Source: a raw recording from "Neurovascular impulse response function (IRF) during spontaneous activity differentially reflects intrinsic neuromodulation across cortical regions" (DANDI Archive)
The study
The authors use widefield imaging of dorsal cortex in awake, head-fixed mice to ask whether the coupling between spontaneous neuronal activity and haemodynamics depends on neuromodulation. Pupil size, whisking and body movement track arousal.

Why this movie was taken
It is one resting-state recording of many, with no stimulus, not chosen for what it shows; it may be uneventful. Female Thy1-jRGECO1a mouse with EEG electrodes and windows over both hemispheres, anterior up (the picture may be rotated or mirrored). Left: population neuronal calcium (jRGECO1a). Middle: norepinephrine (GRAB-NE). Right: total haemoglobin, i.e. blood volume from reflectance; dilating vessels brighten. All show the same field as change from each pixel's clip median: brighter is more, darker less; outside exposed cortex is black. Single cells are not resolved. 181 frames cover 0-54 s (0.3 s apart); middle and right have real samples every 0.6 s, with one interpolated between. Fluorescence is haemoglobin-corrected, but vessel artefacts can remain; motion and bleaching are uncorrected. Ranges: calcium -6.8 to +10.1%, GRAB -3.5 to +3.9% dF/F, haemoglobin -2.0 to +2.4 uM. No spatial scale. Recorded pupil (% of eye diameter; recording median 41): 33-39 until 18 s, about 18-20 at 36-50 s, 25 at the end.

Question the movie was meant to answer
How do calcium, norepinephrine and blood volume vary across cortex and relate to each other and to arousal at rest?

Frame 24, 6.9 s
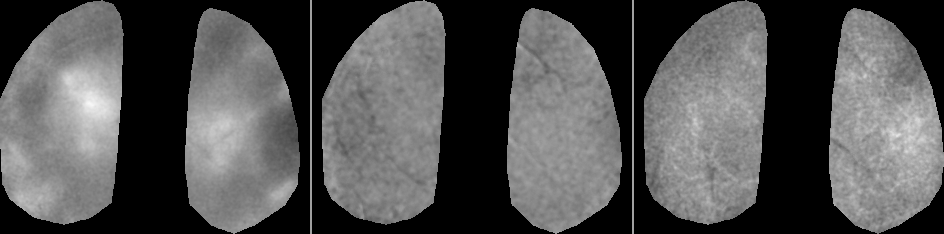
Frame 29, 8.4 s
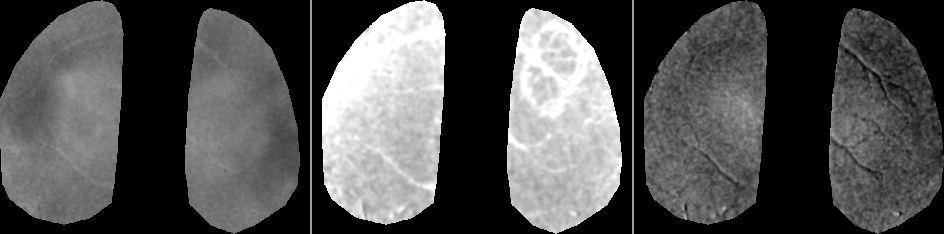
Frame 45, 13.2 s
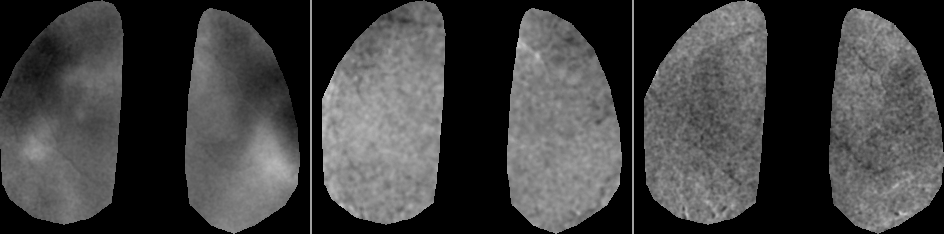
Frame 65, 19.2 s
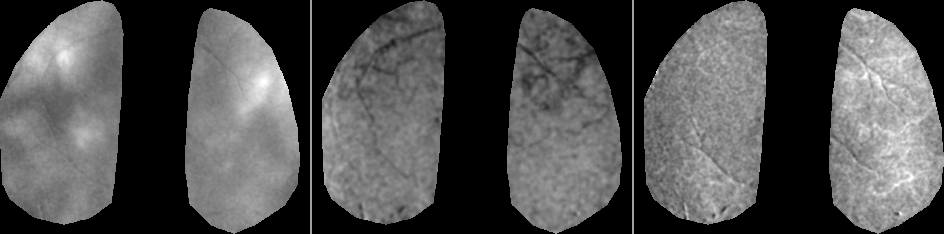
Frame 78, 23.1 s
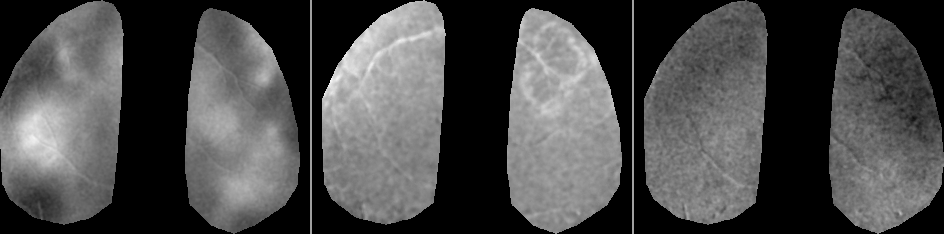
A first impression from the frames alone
Activity repeatedly stops at one fixed, sharp line, and a narrow stripe along that line sometimes fires. Seen: the anterolateral activation ends at the same nearly straight medial border at 26.1, 27.0 and 47.7 s. At 16.8, 43.2 and 52.2 s the contrast reverses across about the same line, with the medial side active and the lateral side quieter. A thin elongated stripe lies close to it at 4.5, 6.0 and 38.4 s. The notes describe alternation between regions but not a fixed border. Inference: this may be a functional boundary, for example between motor and somatosensory territory, with a narrow transition zone that can be recruited separately. The reversal of sign argues against a static shadow. A nearby vessel could still sharpen the edge, and no atlas registration is given.

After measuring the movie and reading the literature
Resting cortical activity keeps stopping at fixed borders
In two of four resting mice, activity near the front-outer edge of the cortex repeatedly stops at the same sharp line in each hemisphere, most likely a border between cortical territories of a kind already described.

Two tests that the biological claim needs could not be run: registration to an atlas or evoked maps, and comparison with raw reflectance. The whole-line test of the stripe came out against it: 0 of 181 frames exceed the threshold on the line, while off-line controls do. And the border was not found in 2 of 4 mice.

What is seen is a fixed line. In left anterolateral cortex, calcium correlation drops along a nearly straight ridge at x=54-57 px. When the lateral zone is active (frames 88, 91, 160), signal falls from 5-7% to 0-1% dF/F across it; in frames 57, 145 and 175 the contrast reverses. Large steps occur in 100 of 181 frames, 58 one way and 42 the other. With the line drawn from one half of the movie and tested on the other, the steepest point lies within 4 px in 68 of 98 large-step frames on the left and 53 of 79 on the right. So the position is usual rather than invariable. Held-out gradients at the line exceed every parallel control, although one control matched the within-4-px fraction. The right counterpart, called less clear by the first reader, measures as strong, and left and right steps rise and fall together (r=0.66).

The two sides change in opposite directions in 25 (left) and 27 (right) of 178 frame transitions. Shading, expression steps and median subtraction cannot do that. The edge is unremarkable in GRAB and survives regression of GRAB and haemoglobin. A faint vessel-like structure near x=58-60 does not follow calcium.

The border repeats in a second run of this mouse and in a second mouse, in both hemispheres, most weakly on the right in the second run. Both positive mice share the EEG preparation and the two negative mice do not, so the reason for the difference is open.

The stripe is visible and brief at frames 15-16, 20 and 129, at about 1.3-1.5% above its flanks where measured. But flanking cortex explains 98% of the signal on the line, and ICA gives a component wider than the stripe. It may be the overlap or thin end of neighbouring zones.

A functional border is the best explanation (about 88%). Seed maps suggest limb-orofacial or M1-S1 territories, which is inference. This kind of result is known: elongated widefield domains lie between primary areas, consistently across mice (PMC10174627), and response properties change sharply at M1/S1 and forelimb-orofacial borders (PMC13331482). The source paper was not found; its record does not mention borders. Only the event-by-event description is left as new.

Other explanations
1. Pial vessel. For: faint extra HbT and GRAB high-pass variance at x about 58-60 (4.1-4.3 vs about 3); raw reflectance unavailable. Against: it does not covary with calcium (|r| at most 0.18 at x=48-64); steps extend >10 px each side with opposite signs; edge and vessel maps correlate at 0.03; edge survives regression. About 4%.
2. Step in expression, background or shading, including from the EEG/window preparation. For: both positive mice share that preparation. Against: scaling cannot make the two sides change in opposite directions (25 and 27 of 178 transitions). About 4%.
3. Processing. Clip-median subtraction could create opposite signs, but not opposite frame-to-frame changes; 0.8-1.5 px smoothing would blur, not create, an edge. Authors' haemoglobin correction could imprint vascular edges; regression argues against. Selected still frames exaggerate how constant the edge is; all 181 frames were used here. About 2%.
4. Chance coincidence of blobs. Held-out gradients exceed all controls in all six lines of the three positive movies. About 2%.
5. Stripe as the overlap or thin end of neighbouring zones rather than its own domain: favoured over a separate unit (98% of variance from flanks; no excess over off-line controls).

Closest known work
PMC10174627 (opened, passages), nearest: widefield calcium ICA in mice. Same: highly eccentric domains lie in regions between primary cortical areas, at locations consistent between animals; domain maps follow functional borders of individuals. Differs: component maps, not frame-by-frame sign reversal at one line.
PMC13331482 (opened, passages): two-photon, reach-to-grasp task. Same: response properties change sharply at area and somatotopic borders; a gradient ridge along M1/S1-forelimb also separates forelimb from anterolateral orofacial representation; a wide strip along the S1-M1 border is most often task-modulated. Differs: task-related single cells, not spontaneous population events.
PMC12885476 (not opened): commentary on that work.
PMC3024435 (not opened; abstract): resting functional connectivity maps of mouse cortex.
PMC7179949 (not opened; abstract): demixing widefield calcium into regional components.
Left as new: only the event-by-event description of sign reversal at one anterolateral line; a descriptive detail.

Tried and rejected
Vessel, gain or shading step, and processing as causes of the line. Selection bias from choosing and scoring the line on the same frames: tested with held-out halves. Whole-line stripe detector: nothing above off-line controls. Local bar detector: finds the visible stripes (frames 16, 20, 129) but also many blobs elsewhere, so its counts are not evidence. ICA: a wider elongated component only. Line in rec_16137770 and rec_16137824: not found. Not possible here: atlas registration, evoked maps, raw reflectance.

